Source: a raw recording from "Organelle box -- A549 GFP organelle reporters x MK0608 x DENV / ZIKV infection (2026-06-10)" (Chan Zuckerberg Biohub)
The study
Live human A549 lung adenocarcinoma cells carry one GFP organelle marker and one mCherry virus reporter. Wells are uninfected or infected with dengue (DENV) or Zika virus, with MK-0608, an inhibitor of viral genome replication, or its solvent DMSO.

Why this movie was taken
It is one of 9 fields of uninfected, DMSO-treated cells (well 08), the control for the drug-treated and dengue-infected wells with this marker. Nobody chose it for its content. Four panels show one field: top left, GFP-TOMM20 (mitochondrial outer membrane); top right, label-free phase, one plane; bottom left, mCherry pAL40, a DENV infection sensor; bottom right, merge (GFP green, mCherry magenta). From general knowledge, not the record, such sensors sit in the endoplasmic reticulum and move to the nucleus once viral protease cuts them. There are four frames, 0, 6, 12 and 18 h after the first; 0.352 µm per pixel. GFP is a maximum projection that may miss part of the cell depth; the mCherry projection is not stated. Display is fixed contrast, gamma 0.7, and bright parts can saturate; bleaching, drift and focus are uncorrected. Cells can move, divide or detach unseen between frames.

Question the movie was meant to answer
Without virus or drug, what do the mitochondria, the sensor signal and the cells look like over 18 h, and does anything change?

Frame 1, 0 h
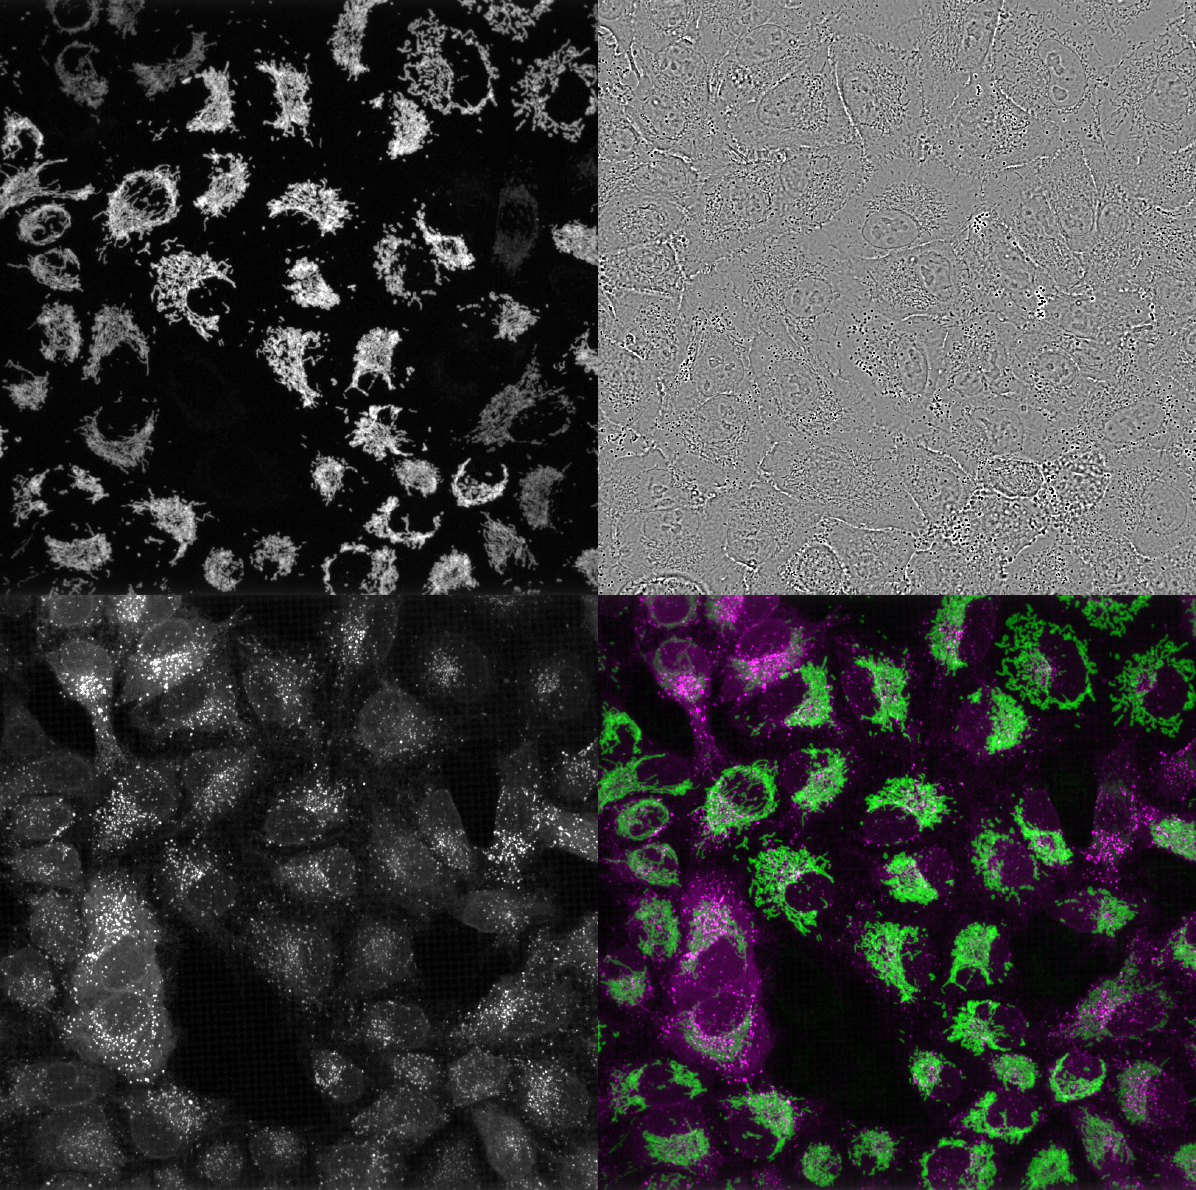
These A549 cells form a nearly confluent epithelial-type sheet, flat and adherent, with oval nuclei and prominent nucleoli in phase. TOMM20, part of the import complex through which most mitochondrial proteins enter, outlines each cell's mitochondria, which normally fuse, divide and travel along microtubules. Here they form dense tubular networks, mostly massed on one side of the nucleus or curled around it, with short separate pieces further out. This looks like a healthy interphase arrangement, though shape alone does not report respiration.

The pAL40 sensor should sit in the endoplasmic reticulum until a viral protease releases it to the nucleus. With no virus, nuclei are generally no brighter than the cytoplasm, and some show a faint rim, consistent with uncut sensor. Its brightest signal, however, is juxtanuclear puncta, probably lysosomes holding acid-resistant mCherry, or aggregates.

Expression varies widely: a few cells carry much more sensor, and cells visible in phase within the central dark patch have almost none of either reporter, so that patch is not simply bare substrate. A few granular, thicker cells lie near the lower right edge; stress or crowding could explain them. The next 18 h will show how much mitochondria, sensor and cell number vary without infection or drug.

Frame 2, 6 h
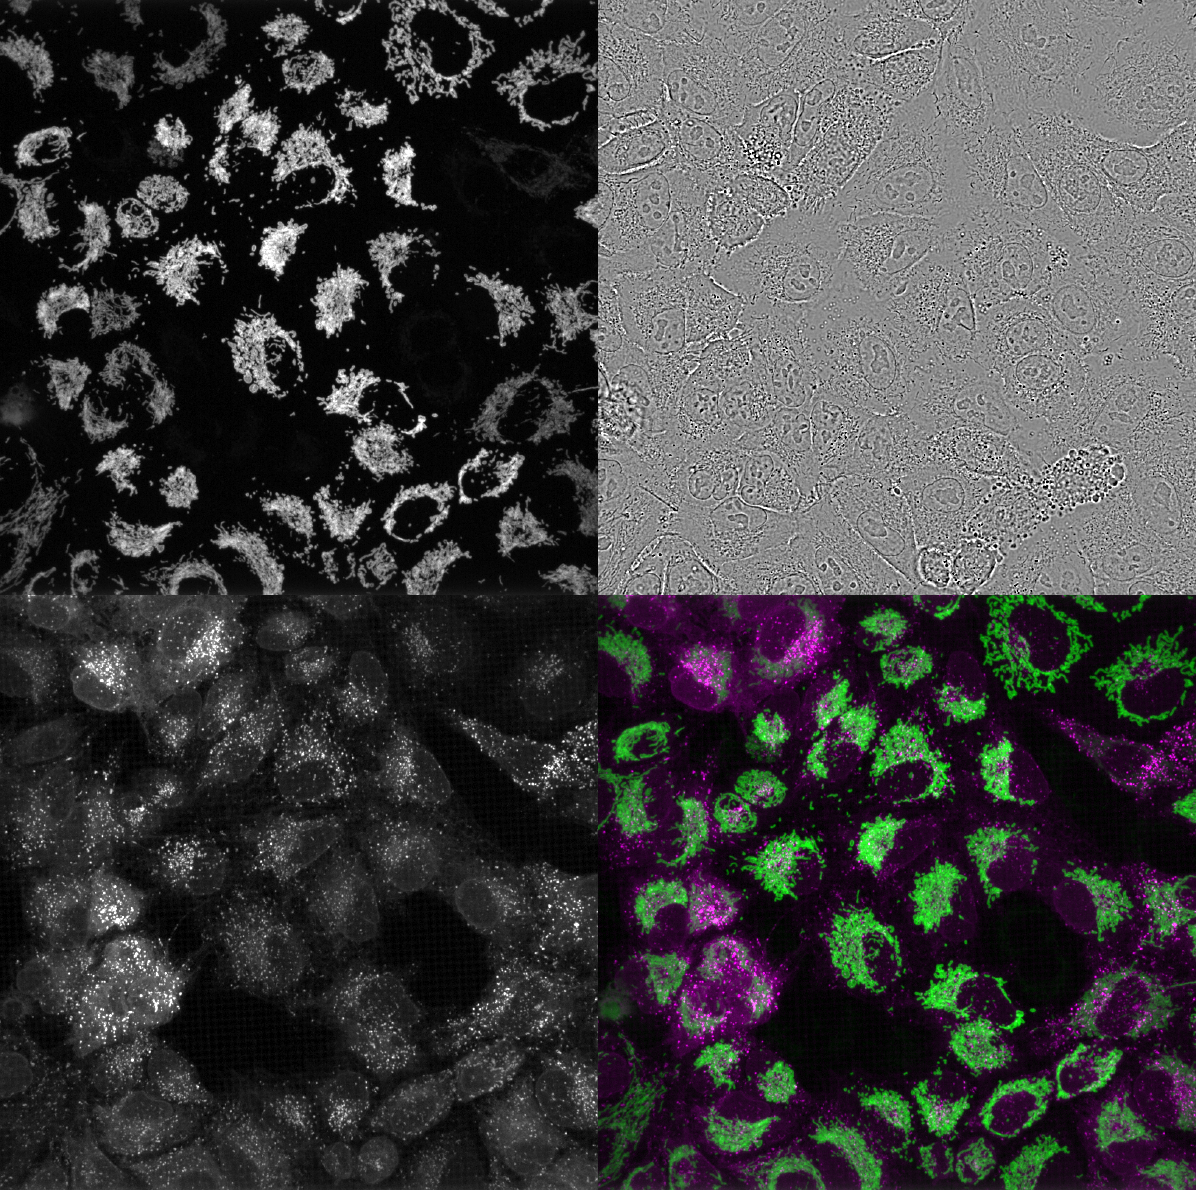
Over six hours the sheet rearranges and probably grows by division: neighbours change places while two large cells at the upper right hardly shift, so the cells are crawling individually, as A549 cells do even near confluence. Small paired cells now lie on the left, at the top and at the lower edge, where two rounded cells touch in phase; they are probably recent daughters, though no mitosis was caught. On the left, where two large sensor-rich cells lay side by side at 0 h, at least three smaller mitochondrial masses with similarly strong sensor now lie, so at least one of the two has probably divided. A rounded, thick cell at the left edge, its TOMM20 blurred above focus, could be dividing or detaching.

Mitochondria keep their one-sided perinuclear arrangement, but several cells seem to show more short, bead-like or ring-shaped pieces. Shifted fusion–fission balance or mild light stress could explain this, as could focus. A heavily vacuolated cell at the lower right still holds discrete mitochondria around its nucleus, so it has not lysed.

The pAL40 sensor stays cytoplasmic and punctate without general nuclear gain, as expected without viral protease. The reporter-poor areas have changed shape, and cells remain visible there in phase, supporting low expression over bare substrate.

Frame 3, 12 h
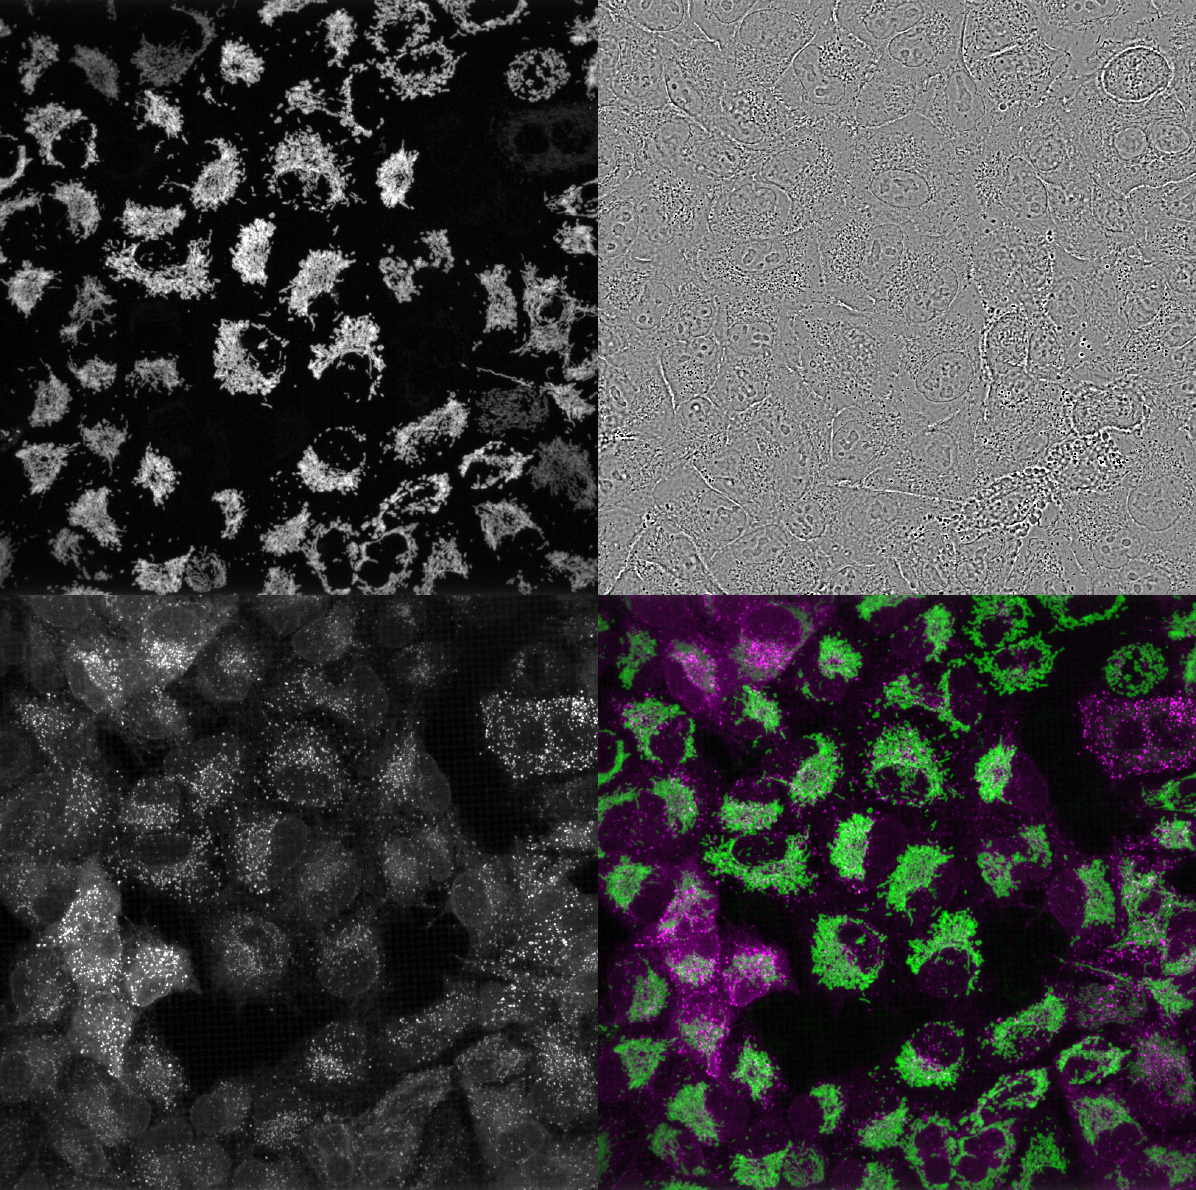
The sheet appears to be growing by division while its interphase cells keep their organisation. At the upper right, one of the two large cells with coarse mitochondria has been replaced by two smaller cells with the same coarse networks, pressed together along a straight boundary, probably its daughters. The other has probably given the rounded cell beside them, whose mitochondria lie scattered as short pieces and whose nuclear outline is gone, probably in mitosis; in other cells, Drp1-driven fission then disperses mitochondria for sharing (PMC8595210). A pinched, thick cell at the right, its mitochondria spread throughout, could be in cytokinesis, but stress is possible. The sensor-rich cluster on the left now holds four small cells with similar sensor and TOMM20, fitting division of the two large cells seen there at 0 h.

Below the rounded cell, a broad TOMM20-poor, sensor-rich patch holds two nuclei side by side. A second such cell already lay at the field edge beside the spindle-shaped one at 6 h, so these may be the two neighbours pressed together, a binucleate cell or daughters.

Elsewhere, mitochondria stay massed beside nuclei, with no obvious general increase in short pieces, which argues against progressive fragmentation. Discrete mitochondria persist around the vacuolated region, so damage there remains local. The thick cell at the left edge is gone, its fate unseen. The pAL40 sensor remains cytoplasmic and punctate without general nuclear gain.

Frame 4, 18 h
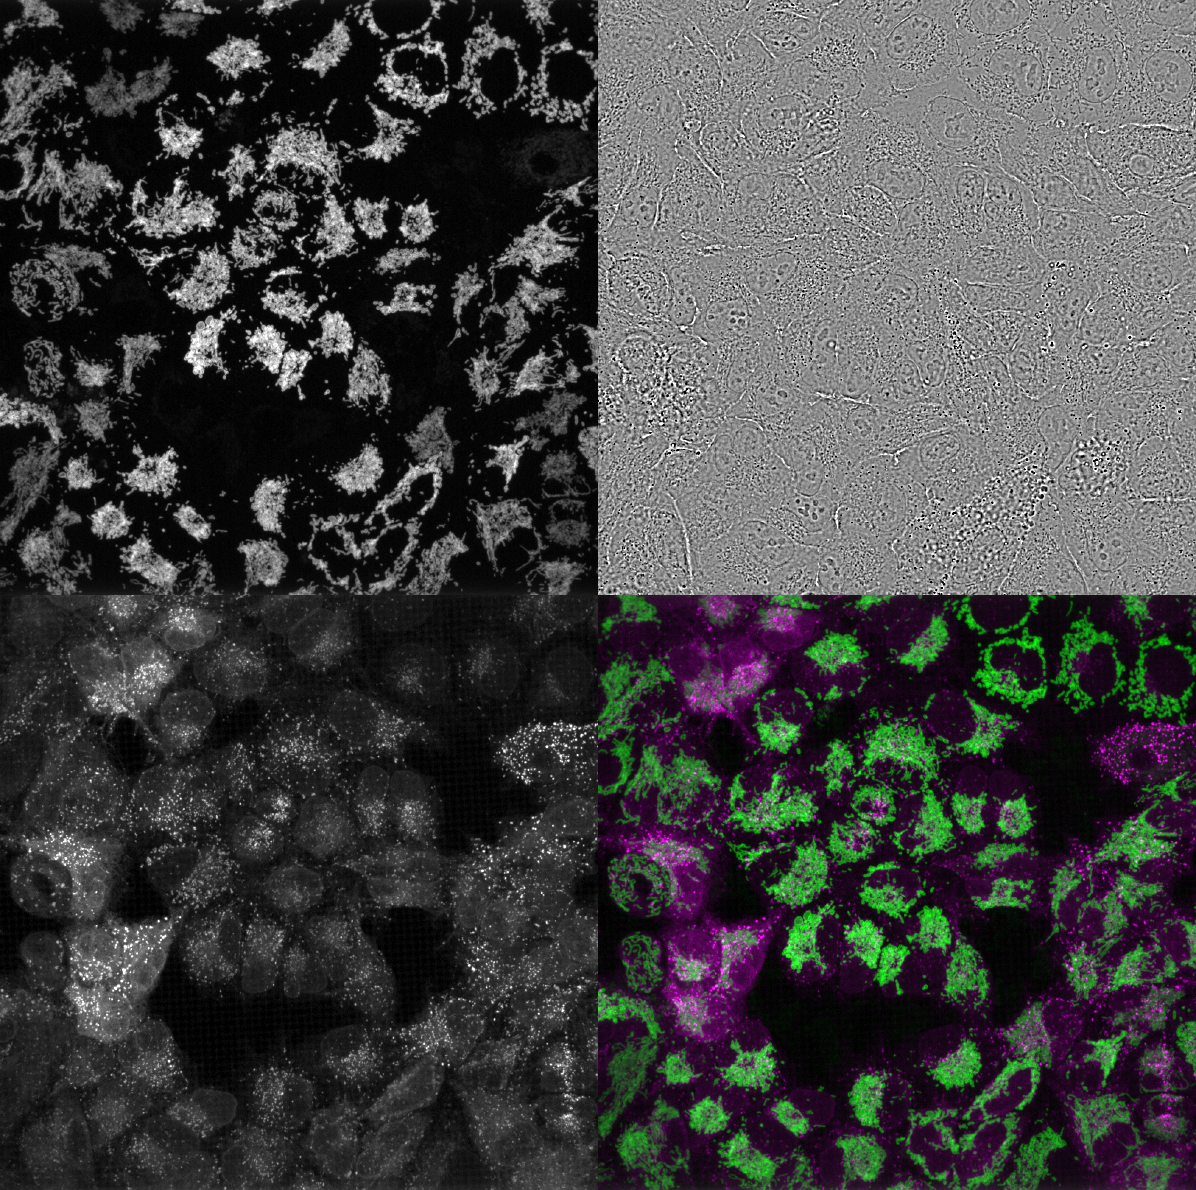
The sheet becomes more crowded through probable divisions while its interphase organisation largely holds; TOMM20-positive area rises from about 36 to 41% of the field. At the upper right, where the rounded cell stood, two flat cells with matching coarse mitochondria now lie side by side, as expected if it finished mitosis. At the lower right, two mirror-image cells with equally weak TOMM20 face each other across a straight boundary in place of one large cell with similar staining, probably another pair of daughters. On the left a rounded cell is probably in metaphase: its mitochondria are dispersed through the cytoplasm, and a central bar, probably the chromosome plate, excludes both mitochondria and sensor. Near the centre, where a few large mitochondrial networks lay apart, many smaller cells now sit close together, several in matched pairs. Division probably contributes, but crawling could also gather cells here. The TOMM20-poor, sensor-rich patch now shows one nucleus; the other may have left the field, so its origin stays open.

Most mitochondria remain tubular and perinuclear, but a few central cells hold hollow, ring-like ones. Because TOMM20 marks the outer membrane, these could be swollen spheres or looped tubules, suggesting local stress rather than general fragmentation.

A new granular patch on the left and the persistent vacuolated area mark baseline heterogeneity. The pAL40 sensor still shows no general nuclear gain, so without virus the sheet moves, probably divides, and keeps its sensor mainly cytoplasmic.

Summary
These A549 cells form a flat, moving sheet in which each cell maintains its own mitochondrial network, normally through fusion, fission and transport along microtubules. At 0 h TOMM20 outlines dense tubular networks massed beside or around nuclei, while the pAL40 sensor is cytoplasmic with bright juxtanuclear puncta. By 6 h neighbours have changed places, small paired cells have appeared, and some mitochondria look shorter. At 12 h that shortening has not visibly progressed. At the upper right, one large cell has been replaced by two abutting cells by 12 h, and its neighbour is rounded with dispersed mitochondria; by 18 h two flat cells with matching networks lie in its place, the movie's best evidence for a completed division. On the left, two large sensor-rich cells at 0 h become at least three by 6 h and four by 12 h, probably by division. At 18 h a mirror-image pair replaces a large cell at the lower right, and a rounded cell on the left is probably in metaphase. By then many small cells crowd the centre, through division, crawling or both. A vacuolated area persists at the lower right, a granular patch appears on the left at 18 h, and the fate of a rounded cell at the left edge is unknown.

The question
Partly answered. Without virus or drug, most mitochondria stay tubular and perinuclear in all four frames, with passing or local short and ring-like forms but no visible progressive fragmentation. The sensor stays mainly cytoplasmic and punctate, without general nuclear gain; some nuclei are faintly visible against thin cytoplasm, so this baseline is not zero. In an infected, DMSO-treated field from another well, the same sensor fills most nuclei by 18 h, so such a change would have been seen here. The sheet does change: cells rearrange between every pair of frames, probably divide in every interval, and crowd the centre by 18 h. TOMM20-positive area rises from about 31 to 41% of the field, and it also rises in two other fields of this well. Six-hour gaps prevent counting divisions or deaths, and focus and bleaching limit comparisons of shape and intensity. One field cannot establish a drug or virus effect.

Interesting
First, upper-right cells keep coarse mitochondria spread around the nucleus, unlike their neighbours' compact masses, from two cells at 0 h to the likely daughters of both at 12 and 18 h. Mitochondrial form may be inherited within a lineage, or reflect cell spreading. Confidence is moderate in the pattern, low in inheritance. Frequent imaging with lineage tracking and measurement of cell area would separate these.

Second, reporter levels are patchy: reporter-poor areas contain cells, and one or two upper-right cells have strong sensor but little TOMM20. Independent silencing or unequal integration could explain this, and sensor-poor cells could be missed in infection scoring. Confidence is high in the variation, low in its cause. Sorting, regrowing and sequencing clones would test it.

Third, bright sensor puncta are present without virus in every frame. They may be lysosomes, where mCherry is known to stay fluorescent (PMC3931630), or aggregates. Confidence is high that they are baseline, low in their identity. LAMP1 co-imaging and blocking lysosomal degradation would help.

